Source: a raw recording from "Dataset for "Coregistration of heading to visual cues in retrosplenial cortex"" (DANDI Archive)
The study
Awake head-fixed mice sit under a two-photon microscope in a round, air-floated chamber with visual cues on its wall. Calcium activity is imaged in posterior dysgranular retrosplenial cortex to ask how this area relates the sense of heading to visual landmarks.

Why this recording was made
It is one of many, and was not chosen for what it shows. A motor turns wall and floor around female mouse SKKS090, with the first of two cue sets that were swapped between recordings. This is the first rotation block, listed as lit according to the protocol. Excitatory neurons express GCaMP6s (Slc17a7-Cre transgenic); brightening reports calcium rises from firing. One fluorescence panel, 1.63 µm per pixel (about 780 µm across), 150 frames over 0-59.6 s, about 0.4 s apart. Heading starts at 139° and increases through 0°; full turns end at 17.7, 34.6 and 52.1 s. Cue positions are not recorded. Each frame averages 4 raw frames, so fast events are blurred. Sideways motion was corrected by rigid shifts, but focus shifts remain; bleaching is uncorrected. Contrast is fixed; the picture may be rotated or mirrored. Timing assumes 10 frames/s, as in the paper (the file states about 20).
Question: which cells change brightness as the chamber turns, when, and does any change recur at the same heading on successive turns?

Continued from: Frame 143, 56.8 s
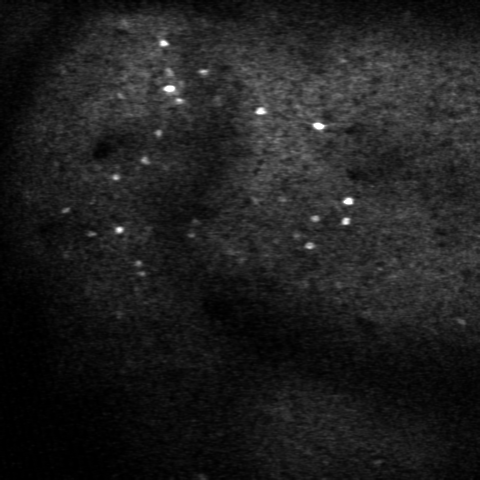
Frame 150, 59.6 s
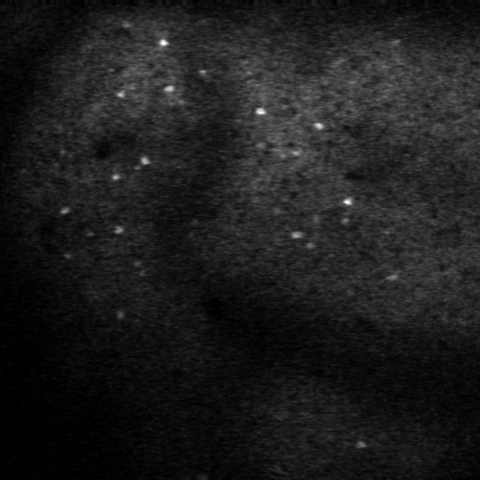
The late-firing central neuron falls quiet again, and its brightness follows the course expected of one burst. It stays intense through about 57.6 s (261°), then dims step by step to a weak body by 59.2 s (294°), a pace that fits GCaMP6s calcium clearance. Its neighbour about 30 µm away stays bright meanwhile, so focus alone is unlikely to explain the fade. Two somata across the upper vessel shadow also weaken gradually.

The last step, to about 302°, is probably an axial shift, and its pattern resembles the earlier excursions. Several intense somata on both sides of the shadow dim at once, the central pair trades prominence again, and new somata appear, one beyond the lower shadow. The neuron recruited near 107° had stayed bright to 294°.

The late riser, active near 237-285°, is a poor candidate for stable heading tuning, because it was dark over most of that range on three earlier passes. Across three full turns and part of a fourth, activity moved between neurons. The closest match was the brief central burst at 334° on the first turn and about 351° on the third, absent on the second; no change recurred at one heading on every turn.

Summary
Retrosplenial excitatory neurons combine visual, head-direction and spatial inputs, as known from other work; here GCaMP6s reports their firing while cues pass a fixed head. About a dozen somata stood out at 0.0 s, and the active set then kept changing. On the first turn, cells rose in stages at 2.0-2.8, 5.2 and 6.4-7.2 s, one central cell burst at 9.6 s, and others rose by 12.4-13.2 s. On the second, an upper-field neuron built up from 25-26 s and a far-side neuron intensified at 30.8-32.0 s. On the third, several cells built up by 42.4 s, the 9.6 s cell burst again at 44.0-46.0 s, and many brightened together near 50 s. A late neuron gave a clean burst, rising after 56.4 s and fading by 59.2 s. A few cells, including the opening trio's uppermost, stayed bright throughout. Brief axial shifts, probably at 0.8, 10.4, 18.0-18.4, 31.6, 34.0, 36.8-38.0 and 59.6 s, and a possible lasting one near 50 s, obscured firing.

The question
The movie answers largely in the negative. It shows which neurons changed and when, but no neuron clearly brightened at the same heading on every turn. The nearest was one central cell that peaked at 334° on turn one and about 351° on turn three, but not on turn two. Matched by position, the early riser (180-195°) never returned, the four central risers did not return together, and the far-margin cell rose at 270-285°, 202-228° and 235-260°. The late neuron of 56.8 s was dark on three earlier passes. Comparing each soma across the three turns, 8 of 113 agreed at the 5% level, close to chance. In another recording of this mouse one soma began to rise near 212-225° on all four passes, so such tuning can be seen under these conditions. Weak tuning, or a few cells, could still be missed: in freely moving mice only about 12% of retrosplenial units met a head-direction criterion (PMC10932540).

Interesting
1. Some neurons stay bright through most headings: the trio's uppermost cell throughout, and the upper-field riser from about 26 to 50 s. They could fire tonically, or hold excess indicator. The persistence is clear, its cause uncertain. Cell-attached recording, or calcium-insensitive excitation of GCaMP, would separate these.

2. The brief axial shifts share one pattern of gains and losses: the same somata near the lower shadow and far side flare while the same in-plane cells dip. The brain probably moves repeatedly toward one displaced position, so flares that look like bursts can be depth changes (fairly confident). Volumetric imaging with a structural red marker would decide.

3. Four of these seven shifts fall near a turn's start or end (0.8, 18.0-18.4, 34.0, 36.8-38.0 s), but three do not, and none accompanies the end of turn three. Axial shifts of several microns are known in head-fixed behaving mice (PMC7318612), so bracing or stepping is plausible, and could mimic tuning (low confidence). Paw and body video, with turns started at varied headings, would test it.

